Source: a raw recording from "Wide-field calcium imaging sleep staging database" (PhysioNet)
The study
A collection of GCaMP recordings from 12 mice at 16.81 Hz, in 10 s epochs that the authors scored as wake, NREM sleep, REM sleep or artefact. The exact mouse line is not given.

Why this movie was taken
It is one of many recordings in a sleep-staging collection. This minute was picked to include a change of scored state if there was one, not for what it shows, so it may be uneventful. Scoring: NREM for 0-30 s, REM for 30-60 s; labels apply to whole 10 s epochs, so the switch is not timed more finely. Live widefield view of the whole dorsal cortex, front apparently up; single cells are not resolved. Grey level shows the processed GCaMP calcium signal: mid-grey baseline, white +3.2%, black -3.2%, black outside the brain. The whole-brain mean appears to have been removed, so shared slow waves are hidden and regions can look opposed. One contrast throughout, not comparable with other movies. 504 frames over 60 s, each the mean of 2, enlarged 4-fold. Scale not recorded; no stimulus is mentioned.

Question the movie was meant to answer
How is relative calcium signal distributed over the dorsal cortex through this minute, and does its pattern or timing differ between the scored states?

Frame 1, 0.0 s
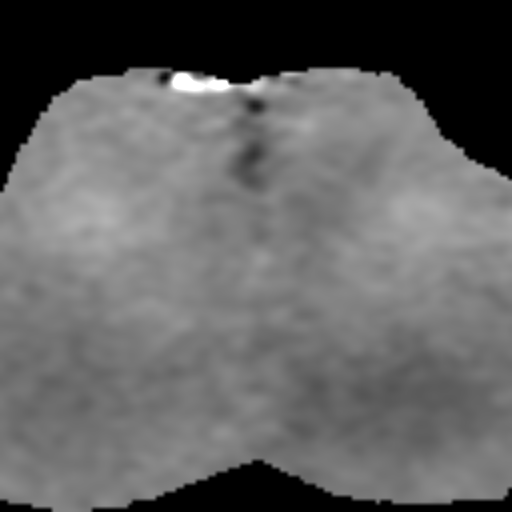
The dorsal cortex of a sleeping mouse is seen here as two mirror-image hemispheres, with frontal and motor areas toward the nose, somatosensory cortex at the sides, retrosplenial cortex along the posterior midline and visual areas behind. GCaMP brightens when calcium enters active neurons, so each patch pools the spiking and synaptic drive of many cells and their processes. In NREM, cortical and thalamic circuits are known to alternate between depolarised up states and silent down states, often as travelling slow waves. In REM, cholinergic drive largely suppresses that alternation, and activity becomes more region-specific. This minute spans a scored NREM-to-REM switch, testing whether the regional balance changes with it.

The mouse is now in scored NREM, and its cortex is already divided front to back: anterior-lateral, probably somatosensory, territories sit about 0.7% above the brain-wide mean on both sides, while posterior, probably visual, cortex sits below it, more deeply in one hemisphere (about -0.7% against -0.4%). The rough bilateral match fits callosal and shared thalamic coupling. Because the mean was removed, a global up or down state could be present unseen. The extreme signals at the frontal margin and anterior midline are probably large vessels or edge effects rather than neuronal activity.

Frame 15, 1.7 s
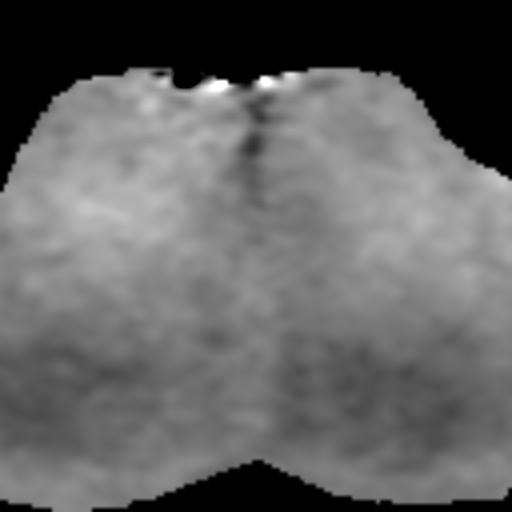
The NREM cortex separates into a relatively active anterior-lateral zone and a relatively quiet posterior zone, both on two sides. The split is not steady. Its lateral half falls below half strength around 0.8-1.0 s, while visual cortex stays about 0.4-0.5% low; then both rebuild over the next second, lateral, probably somatosensory, cortex rising clearly by 1.4 s as the visual deficit deepens to about -0.9%. Only a narrow strip at the very midline stays near the mean. Retrosplenial cortex just beside it is as low as visual cortex in one hemisphere and moderately low in the other, so it mostly shares the posterior deficit, and the strip may owe its difference to the sagittal sinus above it.

Waxing and waning within about a second fits NREM slow activity, in which somatosensory and visual networks probably enter depolarised states at different times or strengths, with callosal and thalamic links keeping the hemispheres roughly matched. With the mean removed, though, the visual cortex need not be silent; it may simply be rising less than its neighbours. The frontal margin flips sign within 0.2 s, which supports reading it as an edge or vessel artefact.

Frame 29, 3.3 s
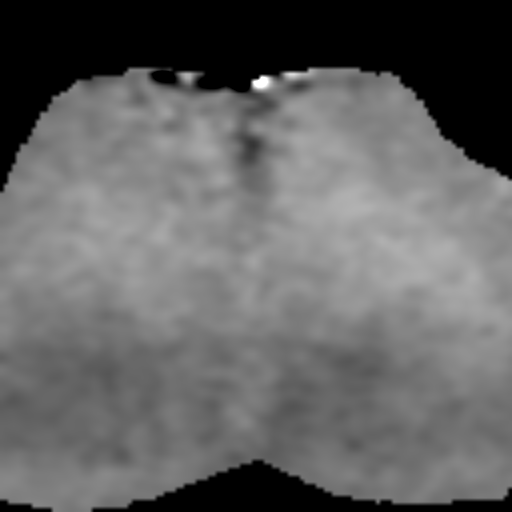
The anterior-posterior imbalance now holds for over a second and a half of NREM, with its strength fluctuating. It is sharpest near 1.8 s, when lateral cortex reaches about 1.0-1.4% above the mean. Visual cortex stays below the mean in both hemispheres; the deficit eases slightly around 2.6-2.9 s, deepens at 3.1 s, mainly in one hemisphere, and softens sharply there by 3.3 s. A lasting posterior deficit therefore carries faster, partly one-sided changes.

The relatively active zone also changes shape. At 1.9 s it is concentrated in lateral, probably somatosensory, cortex. These foci weaken by 2.7 s, and by 3.1-3.3 s the zone is broader, reaching toward the midline across central cortex. Cortico-cortical spread of depolarisation could do this, but so could lateral activity falling while medial activity rises independently; no clear travelling front is visible. The beaded midline deficit between the frontal areas changes form between neighbouring frames, which favours a vessel or motion artefact over neuronal silence.

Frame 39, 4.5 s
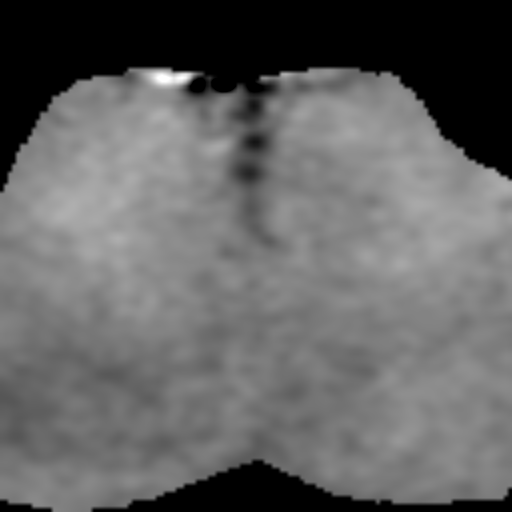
The sleeping cortex keeps its anterior-posterior imbalance through most of this NREM interval, then loses it unevenly. Visual areas stay about 0.5% below the mean in both hemispheres from 3.6 to 4.3 s. Retrosplenial cortex beside the midline is low with them in one hemisphere (down to about -0.7%) but nearer the mean in the other, so this medial territory is itself lopsided. By 4.5 s the visual deficit has lifted laterally in the hemisphere with the low retrosplenial cortex, whose medial part stays low, while it persists laterally in the partner. Callosal and shared thalamic coupling therefore does not enforce exact symmetry.

The broad active zone also retreats from the midline. Medial frontal, probably motor, cortex dips on the side where visual cortex later recovers, weakly at 3.6-3.7 s and more at 4.2 s, before returning above the mean. Lateral, probably somatosensory, cortex of the other hemisphere brightens around 4.3 s. Local down states could produce such brief regional dips, but with the mean removed, weaker participation in a shared up state would look the same.

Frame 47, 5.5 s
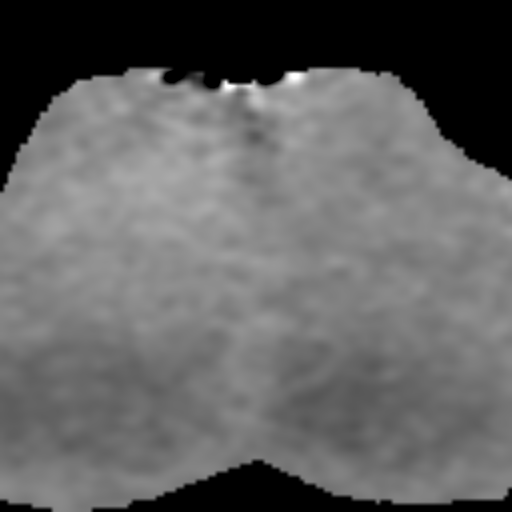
The sleeping cortex rebuilds its two-sided posterior deficit in NREM, and the hemisphere whose lateral visual areas had just recovered rejoins from a low medial core. Its retrosplenial and adjoining medial cortex has not recovered at all: it stays about 0.4-0.5% below the mean from 4.7 to 5.5 s. Lateral visual cortex in the same hemisphere is near the mean at 4.7 s, dips at 5.0 s, eases slightly at 5.1 s and is clearly low again by 5.4-5.5 s. Spread from the persistent medial low phase through local visual connections could explain this, but so could separate areas dropping at different times, since no continuous front is visible.

The other hemisphere's visual cortex stays low throughout, with fluctuating depth, while its retrosplenial cortex is only slightly low. The midline itself remains near the mean, but it is too narrow and too close to the sagittal sinus to stand for retrosplenial neurons. By 5.4 s relatively active cortex again reaches the midline centrally, which partly reverses the earlier retreat. The anterior midline deficit fades unevenly over the second, probably reflecting blood-volume or motion effects around the sinus.

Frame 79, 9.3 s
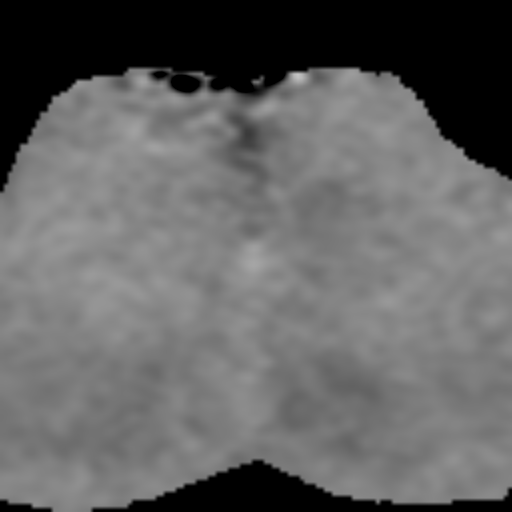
The sleeping cortex, still in NREM, gives one more strong anterior-posterior split and then relaxes toward balance. The two-sided visual deficit persists at 6.1 s and is weaker by 6.8 s. Between about 7.3 and 7.9 s anterior-lateral, probably somatosensory, cortex surges on both sides to about 0.8-1.0% above the mean, while the posterior deficit is deepest in medial, retrosplenial-side cortex of one hemisphere. Both fall off within about 0.3 s at 8.0-8.1 s. Medial frontal, probably motor, cortex dips on one side at 6.8 s, rises with the surge, then is weakly low on both sides at 8.7 s while lateral patches stand above it. By 9.3 s contrast is faint apart from modest lateral excess and a lingering one-sided medial posterior deficit.

A paired lateral surge lasting about half a second fits an up state strongest in somatosensory networks, or one that posterior cortex joined weakly; callosal and thalamic links probably pair the sides. No front connects the areas, so travel is unproven.

A small midline spot brightens at 6.8 s and around 8.5 s and is lost through the lateral surge. Tissue beneath the sagittal sinus may follow the shared signal poorly, so this spot could be vascular.

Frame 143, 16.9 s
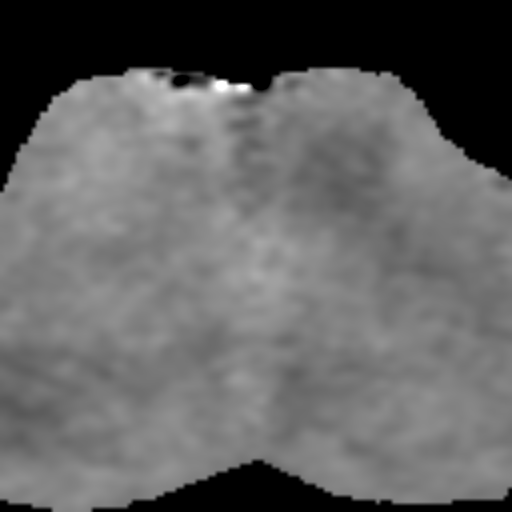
The sleeping cortex stays in scored NREM and goes through near-balance before a stronger regional split returns. Medial frontal, probably motor, cortex of one hemisphere is low at 10.6 s while visual deficits are modest; at 13.1 s visual cortex is almost at the mean. By 15.6 s visual cortex is well below the mean on both sides, while anterior-lateral, probably motor-somatosensory, cortex stands above it, more in one hemisphere. At 16.9 s one hemisphere's visual cortex has largely recovered, yet its frontal, probably motor, cortex is again low; the other hemisphere keeps a lateral visual deficit. Motor and visual networks can therefore leave a low phase separately, even within one hemisphere, as local slow-wave activity would allow. Samples over a second apart cannot show whether waves travelled between them.

A midline strip stands above the mean at 15.6 s, when visual deficits are deep, but it is just as bright at 13.1 s, when they are almost gone. Retrosplenial cortex immediately beside it is at the mean on one side and clearly low on the other. The strip therefore probably reflects vessel-covered tissue following the shared signal poorly, or blood volume, more than retrosplenial activation.

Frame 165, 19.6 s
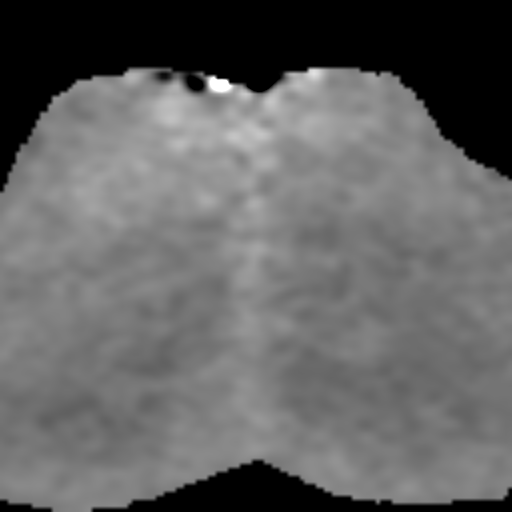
The sleeping cortex, still in scored NREM, lets its regional contrast fade almost to balance, then rebuilds an anterior-posterior split. The one-sided frontal, probably motor, deficit eases by 17.4 s, and by 17.8 s anterior-lateral cortex stands above the mean on both sides. Both hemispheres are nearly even at 18.3-18.7 s. By 19.6 s frontal cortex is relatively active on both sides while central and visual areas sit low. Frontal and posterior networks are probably diverging again in their slow activity, although the balanced interval could conceal a strong shared up or down state.

A narrow midline strip appears faintly at 18.7 s and is continuous from frontal to retrosplenial levels by 19.1 s, before the frontal rise. It crosses several cortical areas and follows the expected course of the sagittal sinus, which strengthens the vascular reading over selective retrosplenial activation. A hidden fall in the shared signal could produce it, as could a blood-volume change or slight motion.

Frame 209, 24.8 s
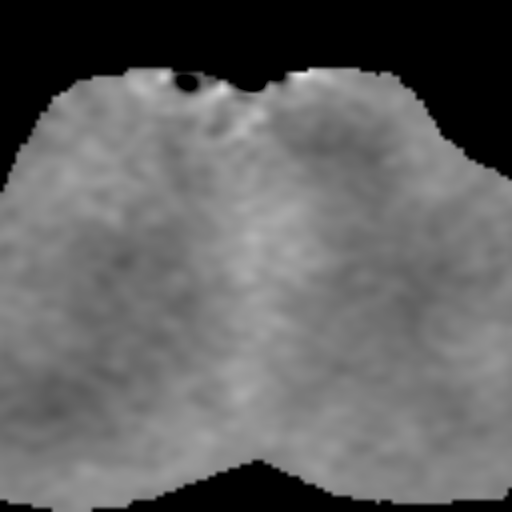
The sleeping cortex, still in scored NREM, moves from an anterior-posterior imbalance toward a medial-lateral one. The frontal rise is lost in one hemisphere by 20.4 s but persists, weaker, in the other. By 22.2 s visual cortex is low on both sides, while anterior-lateral, probably motor-somatosensory, cortex stands above the mean, mainly in the hemisphere that kept its frontal excess. That hemisphere's lateral visual deficit lasts through 24.8 s, whereas its partner's shrinks by 24.0 s and is nearly gone by 24.8 s. Frontal, probably motor, cortex of the partner hemisphere then drops clearly. This diagonal pairing resembles 16.9 s, so local low phases may recur in a similar arrangement.

At 24.8 s central-lateral, probably somatosensory, cortex is low on both sides, while medial cortex is relatively active in a band reaching beyond the midline into the partner hemisphere. A band that broad is hard to attribute to the sagittal sinus alone, so medial motor and retrosplenial neurons probably contribute, although subtracting a shared fall could exaggerate it. This single sample cannot establish an early move toward REM.

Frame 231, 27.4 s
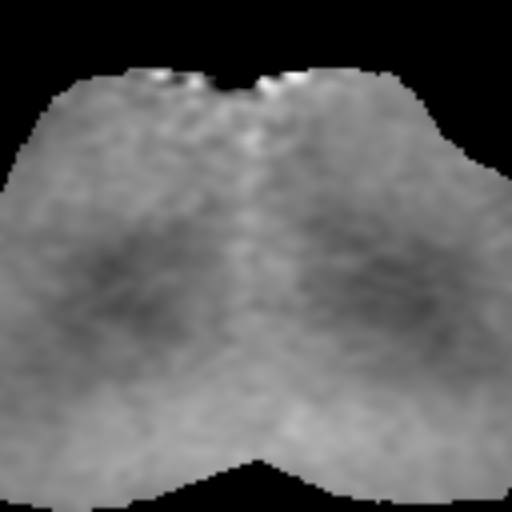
The sleeping cortex turns its regional balance around while still in scored NREM: central-lateral, probably somatosensory, cortex becomes the low territory, and the most posterior visual cortex, low until recently, rises above the mean with retrosplenial cortex. The somatosensory deficit of the last note is sustained, consolidating in both hemispheres by 25.6 s, fluctuating, and deepening on both sides to nearly -0.9% at 27.4 s. The posterior rise is abrupt around 27.0 s; by 27.4 s it forms one relatively active zone across the midline, while more anterior and lateral visual cortex, including the remaining one-sided deficit, has only climbed back to about the mean. The frontal deficit weakens unevenly, while the broad medial band narrows toward the midline.

Somatosensory circuits are probably less depolarised than posterior ones, with callosal and thalamic links pairing the sides, though a smaller share in a common rise would look identical. In other mice, REM-like activation of retrosplenial and visual cortex becomes more frequent in the 20 s before REM, but it also comes and goes within NREM [PMC9653484]. This shift could be an early transition, or REM already begun inside a coarsely scored epoch; NREM fluctuation remains possible unless it persists.

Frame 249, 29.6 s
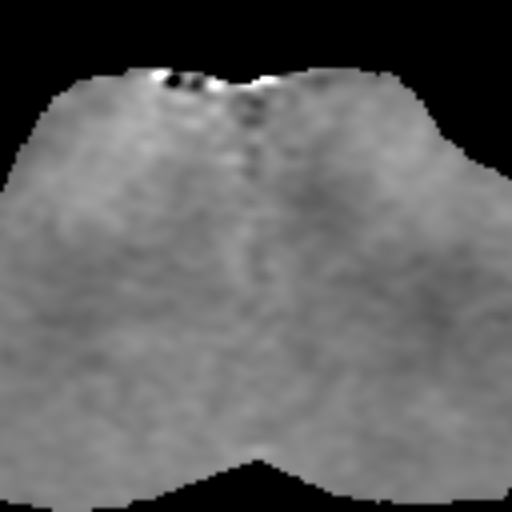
The sleeping cortex carries its reversed pattern to a peak and then lets it weaken, still in scored NREM. Near 27.7-28.2 s, central-lateral, probably somatosensory, cortex is at its lowest on both sides (about -1.1%), while posterior visual and retrosplenial cortex form a relatively active zone. From 28.5 s the somatosensory deficit lifts, faster in one hemisphere, to about -0.3% and -0.6% by 29.6 s. The posterior excess shrinks alongside it to roughly half or less, but retrosplenial cortex and the posterior visual edge remain above the mean. Anterior-lateral cortex stays modestly active on both sides, while the slower hemisphere keeps a lateral deficit and a medial frontal, probably motor, one.

Having lasted about five seconds, the somatosensory deficit outlived a typical single down state, so it probably reflects a slower change in regional drive, or repeated cycles hidden by mean removal. The joint fading could be real network coupling or partly the arithmetic of that removal. Because the pattern weakens without disappearing, a transition toward REM that proceeds in surges remains possible; in other mice such posterior activation is typically intermittent [PMC9653484].

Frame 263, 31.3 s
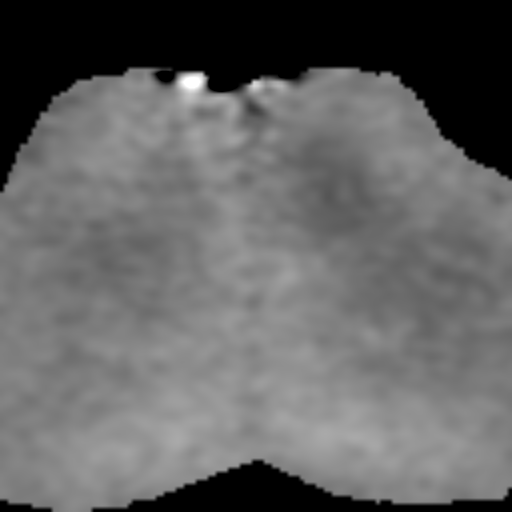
The mouse's cortex crosses into the epoch scored REM with its posterior areas relatively active, and nothing breaks at 30 s. Retrosplenial cortex and the posterior visual edge are above the mean on both sides of the boundary, then surge at 31.3 s, when the posterior edge reaches about 0.9% and the excess broadens across visual cortex. The scored switch therefore falls within a pattern already running rather than marking its start.

Medial frontal, probably motor, cortex of one hemisphere is low from before 29.8 s, deepens through the interval and is lowest at 31.3 s. By 30.4 s its deficit is separable from a second, central-lateral one, probably somatosensory. The partner hemisphere has a weaker somatosensory deficit, while anterior-lateral cortex loses its earlier excess. A medial band is relatively active by 30.4 s and, though uneven, joins the posterior zone.

Rising cholinergic drive could favour retrosplenial and visual circuits as REM begins; in other mice these areas dominate REM while motor cortex is suppressed [PMC9653484]. However, similar patterns appeared in NREM, and vessels or mean subtraction may contribute to the band.

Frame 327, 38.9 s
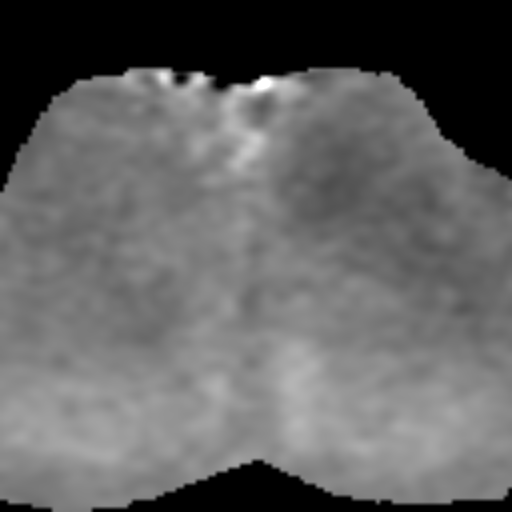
The cortex settles into a steadier posterior-dominant balance in scored REM: retrosplenial cortex beside the midline stays above the brain-wide mean throughout 31.3-38.9 s, and visual cortex does so most of the time, slipping just below the mean in one hemisphere around 32-33 s. In most of NREM visual cortex was low. Central-lateral, probably somatosensory, cortex stays relatively low on both sides, varying in depth. The posterior excess is strongest near 31.5 s and again at 38.5-38.9 s, so it comes in surges on a lasting base. This persistence strengthens the idea that the shift near 27 s was an early move toward REM.

Retrosplenial cortex forms paired bands beside the midline, separable by 33-34 s and strongest by 37.6-38.9 s, reaching about 1.0% in one hemisphere against 0.6% in the other. A less active strip separates them, so neurons flanking the sinus explain them better than the sinus itself. Hippocampal theta, known to modulate retrosplenial activity in REM [PMC8219679], and cholinergic drive probably contribute.

Medial frontal, probably motor, cortex on that same side nearly recovers at 33.8 s, then sinks again, deepest at 38.9 s, so local fluctuation continues in REM. The irregular anterior-midline brightening from 35.1 s is probably vascular or motion-related.

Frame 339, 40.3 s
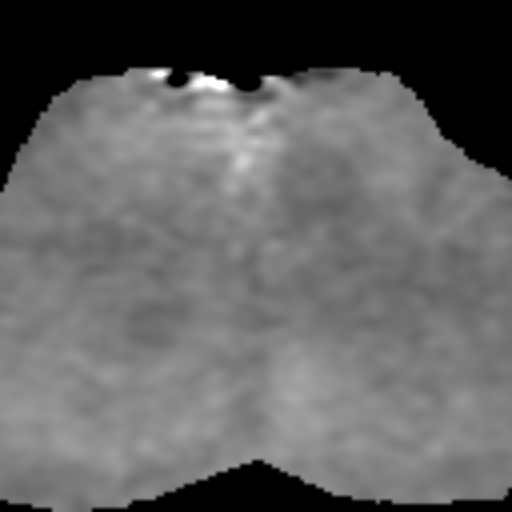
In scored REM, the cortex keeps its posterior-dominant pattern but loses contrast, and its areas change on different schedules. Medial frontal, probably motor, cortex in the hemisphere with the deep deficit partly recovers within about 0.2 s, briefly leaving a lateral, probably somatosensory, low focus by 39.1 s. That focus softens by 39.4 s, and a shallower motor deficit returns from 39.6 s. Local inhibition or synaptic drive is probably still fluctuating quickly beneath the slower REM balance.

Visual cortex stays broadly active on both sides to 39.4 s, then weakens; by 40.1-40.3 s its lateral part is near the mean in the hemisphere with the motor deficit. Retrosplenial cortex beside it remains relatively active in every frame, so this medial circuit probably receives more sustained drive, perhaps hippocampal, than visual cortex does. The low strip along the midline persists too, again favouring flanking tissue over the sinus. Mean subtraction could still account for part of the joint fading.

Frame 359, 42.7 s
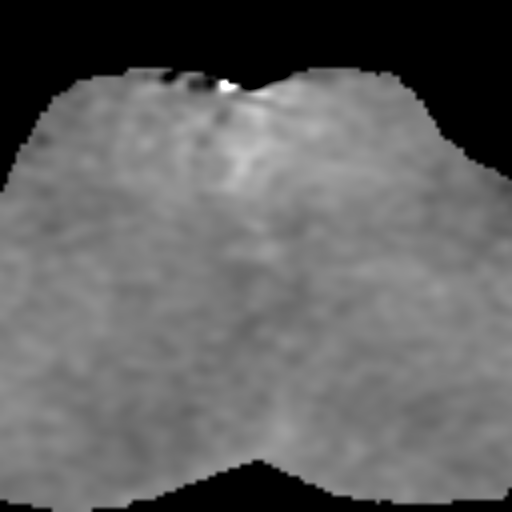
The cortex, still in scored REM, lets its posterior-dominant balance lapse. Visual areas drop abruptly to about the mean at 40.7 s, partly recover by 41.4-41.5 s, then fade again. By 42.7 s, patches of visual cortex sit slightly low on both sides. Retrosplenial excess, strongest in one hemisphere, outlasts the visual excess there, still about 0.5% above the mean at 41.5 s, but shrinks to a small posterior focus by 42.7 s, so the sustained medial drive I proposed is not constant.

Frontal, probably motor, cortex with the recurring deficit recovers unevenly: a weak low patch remains at 41.2 s, but by 42.7 s both frontal areas stand clearly above the mean. Anterior-lateral cortex is low on both sides at 41.2-42.3 s, while more posterior lateral cortex, probably somatosensory, rises from its long deficit to about 0.3% above the mean. Drive is probably redistributing among networks within REM, perhaps as cholinergic or hippocampal input fluctuates, although mean subtraction could make frontal and visual areas look opposed. The anterior-midline focus pulses too irregularly to separate neurons from vessels or motion.

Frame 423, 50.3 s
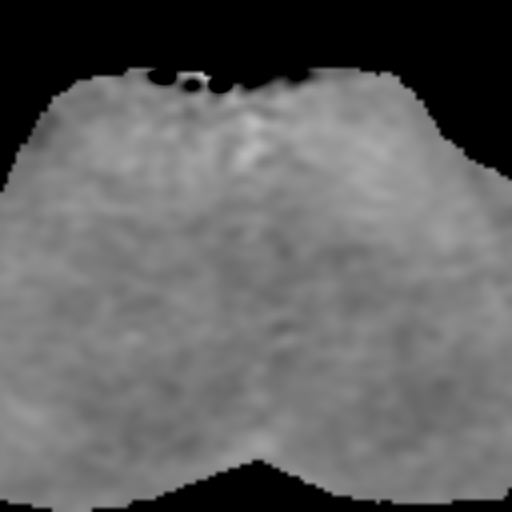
The cortex, still in scored REM, swaps its early posterior-dominant balance for a frontal-and-lateral one. Medial posterior cortex, including retrosplenial areas, is low by 44.0-45.2 s, while medial frontal, probably motor, cortex stands above the mean. Central-lateral, probably somatosensory, cortex is raised on both sides at about 44-45 s; by 46.5-47 s this part fades, leaving relative activity nearer the lateral edges, which lasts through 49.0 s. Anterior-lateral cortex is low through most of this time. From about 47 s a second low territory forms in central-medial cortex. In one hemisphere the frontal excess lies more laterally from 47.8 s and forms a broad patch by 49.0 s. At 50.3 s both frontal areas remain about 0.6-0.8% above the mean, while lateral excess has weakened and visual cortex is slightly low in one hemisphere.

Frontal and somatosensory circuits are probably receiving more drive, perhaps through shifting thalamic or cholinergic input, while retrosplenial drive wanes. Mean subtraction could exaggerate that opposition, and the change of frontal focus does not show that activity travelled. The posterior dominance I called steadier was therefore a phase lasting several seconds, not a constant signature of REM.

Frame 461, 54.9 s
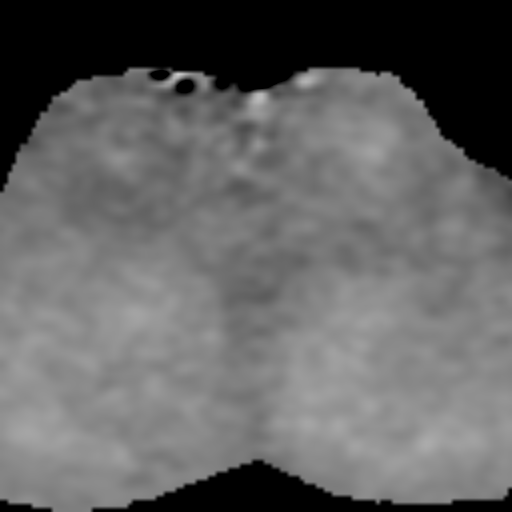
The cortex, still in scored REM, abruptly trades its frontal excess for renewed posterior activity. Frontal, probably motor, cortex strengthens through 51.1-52.6 s, mostly in one hemisphere, while central cortex stays low. At 53.3 s anterior-lateral foci stand out on both sides, and by 54.2 s frontal excess remains mainly in one hemisphere. Then, from about 54.5 to 54.9 s, the balance flips: anterior-lateral, probably motor-somatosensory, cortex falls below the mean in both hemispheres, starting together within about 0.1 s, as visual cortex climbs to roughly 0.5% above it on both sides.

A switch this fast and bilateral probably reflects a shared input reaching posterior cortex, with callosal and thalamic links pairing the sides. In other mice, retrosplenial and visual activation in REM is often transient, stronger in phasic REM and follows pontine waves [PMC9653484]; nothing here reports such waves. Mean subtraction makes a posterior rise and an anterior fall appear simultaneous, so their order cannot be read.

A low strip remains at the midline, but retrosplenial cortex beside it has risen with visual cortex, to about 0.5% in one hemisphere and less in the other. The strip therefore probably reflects sinus-covered tissue following a shared rise poorly, although at 54.2 s the low zone is broader, which suggests a cortical contribution then.

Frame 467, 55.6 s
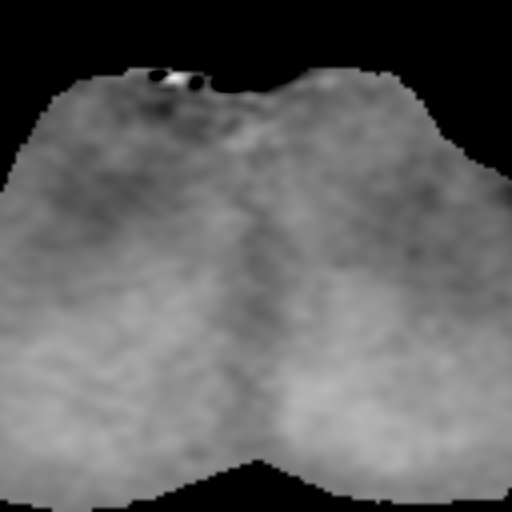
In scored REM, the cortex deepens its swing toward posterior activity, and both anterior-lateral territories sink further together. Anterior-lateral, probably motor-somatosensory, cortex is already below the mean on both sides at 54.9 s, deeper in one hemisphere; its partner started from a frontal excess and so ends shallower. By 55.5 s the two reach about -0.9% and -0.7% and are broad. Visual cortex strengthens equally on both sides to nearly 0.8%, with adjoining central cortex, while medial frontal cortex stays nearer the mean between the two low zones.

Drive is probably shifting toward posterior networks within REM, with callosal or shared thalamic links pairing the sides closely in time but not in strength. Mean subtraction could make part of the anterior drop a reflection of the posterior rise.

The low midline strip narrows by 55.5 s. Retrosplenial cortex beside it rises to about 0.8% in one hemisphere, as strong as visual cortex, but only about 0.3% in the other. Retrosplenial circuits are therefore recruited with visual ones, unequally between hemispheres, and the strip probably reflects the sinus.

